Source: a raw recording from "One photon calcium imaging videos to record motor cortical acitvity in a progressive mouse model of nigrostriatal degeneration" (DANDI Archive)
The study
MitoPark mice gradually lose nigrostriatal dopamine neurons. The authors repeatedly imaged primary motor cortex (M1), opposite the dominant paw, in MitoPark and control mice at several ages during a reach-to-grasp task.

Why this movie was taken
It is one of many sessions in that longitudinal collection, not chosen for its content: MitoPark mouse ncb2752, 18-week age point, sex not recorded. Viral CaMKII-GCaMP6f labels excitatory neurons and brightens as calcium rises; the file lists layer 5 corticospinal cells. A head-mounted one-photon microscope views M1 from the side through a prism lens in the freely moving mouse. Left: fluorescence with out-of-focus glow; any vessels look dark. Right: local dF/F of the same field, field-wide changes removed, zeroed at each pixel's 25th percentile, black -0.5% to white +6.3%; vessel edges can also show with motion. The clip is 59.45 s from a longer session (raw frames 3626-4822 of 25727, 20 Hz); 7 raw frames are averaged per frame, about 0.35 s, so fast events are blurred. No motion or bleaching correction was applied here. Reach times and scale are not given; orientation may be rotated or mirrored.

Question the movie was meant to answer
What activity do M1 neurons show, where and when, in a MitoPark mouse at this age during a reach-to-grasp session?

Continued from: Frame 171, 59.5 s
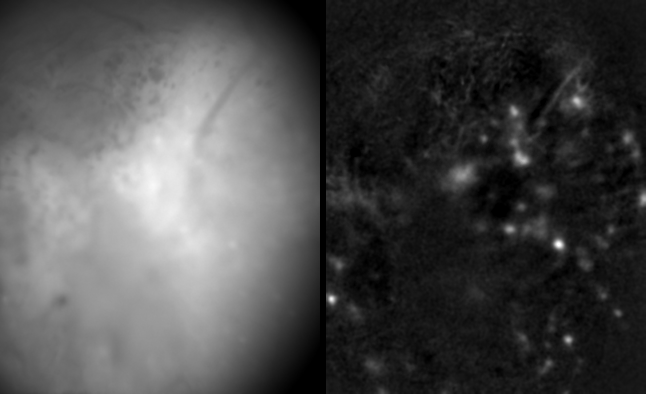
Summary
M1 excitatory neurons integrate cortical, thalamic and local input. Their spikes admit calcium, which GCaMP6f reports as a delayed, smoothed signal. The file lists layer 5 corticospinal cells, but the movie itself cannot confirm that identity.

Activity was sparse throughout, usually about ten strongly active compact sites at once (range 3 to 20), and moved among changing subsets. An active opening thinned within 5 s, and one neuron built up over several seconds to lead by 10.8 s. Recruitment widened sharply by 15.7 s and was broadest near 16 s; within it a packed group at the vessel's end narrowed to one dominant member from 16.8 s. From about 21 to 35 s the field was quietest, although an arc of about nine cells fired near the vessel at 28.0 s. Intense single-cell bouts followed at 38.5, 39.9 and 41.6 s, then a lull at 44 s, a row at 46.5 s and two groups that narrowed by 48.3 s. A second broad episode held from 49.7 to 51.4 s, then fell by about half; stepwise recruitment resumed at 53.9 s and turnover continued to 59.5 s. A typical bout lasted 1 to 2 s, and about two thirds of sites fired in more than one bout.

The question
The movie answers this partly. Most pairs of distant cells were uncorrelated, yet the number of active cells rose and fell more than independently timed cells would, so staggered firing rode on shared waxing and waning. Activity was often near the vessel's end and in the brightest tissue, with other cells beyond the vessel and on the opposite side. The frames at 0.0, 15.7 and 50.4 s show wide recruitment, 28.0 and 46.5 s local groups, and 32.5 and 44.1 s lulls.

"When" is known only in clip time: without reach times, nothing can be assigned to reaching, grasping or rest. In other mice, corticospinal cells fired in a timed sequence around successful precise pulls (PMC10175564); that cannot be tested here. Removing field-wide changes hides any global signal. Two control-mouse clips of the same age showed similar bout lengths and turnover, and active-cell number varied widely between animals, so nothing seen here can be credited to dopamine loss.

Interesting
1. Close neighbours start together, then diverge or hand over (15.7–18.9 s, 46.9–50.0 s). Across the clip, sites one to two cell-widths apart were somewhat correlated and farther pairs were not. Staggered input or local inhibition could produce this. I am moderately sure of the divergence but unsure of its cause, because one-photon signals mix. Two-photon imaging with motion correction, then silencing of local interneurons, would test it.

2. Two widely separated sites, one beyond the vessel and one at the opposite edge, were active together near 40–42, 47.6–51.4 and 59.1–59.5 s. Their correlation (0.54) was borderline against time-shifted traces and the pair was picked after the fact; each also fired without the other. They may belong to a recurring ensemble, with low confidence. Cell extraction across the whole session would test it.

3. Tissue movement did not drive the recruitment. Field displacement never exceeded about 0.6 of a displayed pixel and was unrelated to the number of active cells; the largest shifts (2.5–4.2, 20.3–21.3, 31.8–36 s) came with few active cells, and broad episodes came with small ones. Focus changes could still distort single onsets. I am fairly sure compact sites reflect firing, but whether they follow behaviour is open. Synchronised behaviour video, an accelerometer and a calcium-insensitive reference fluorophore would test that.

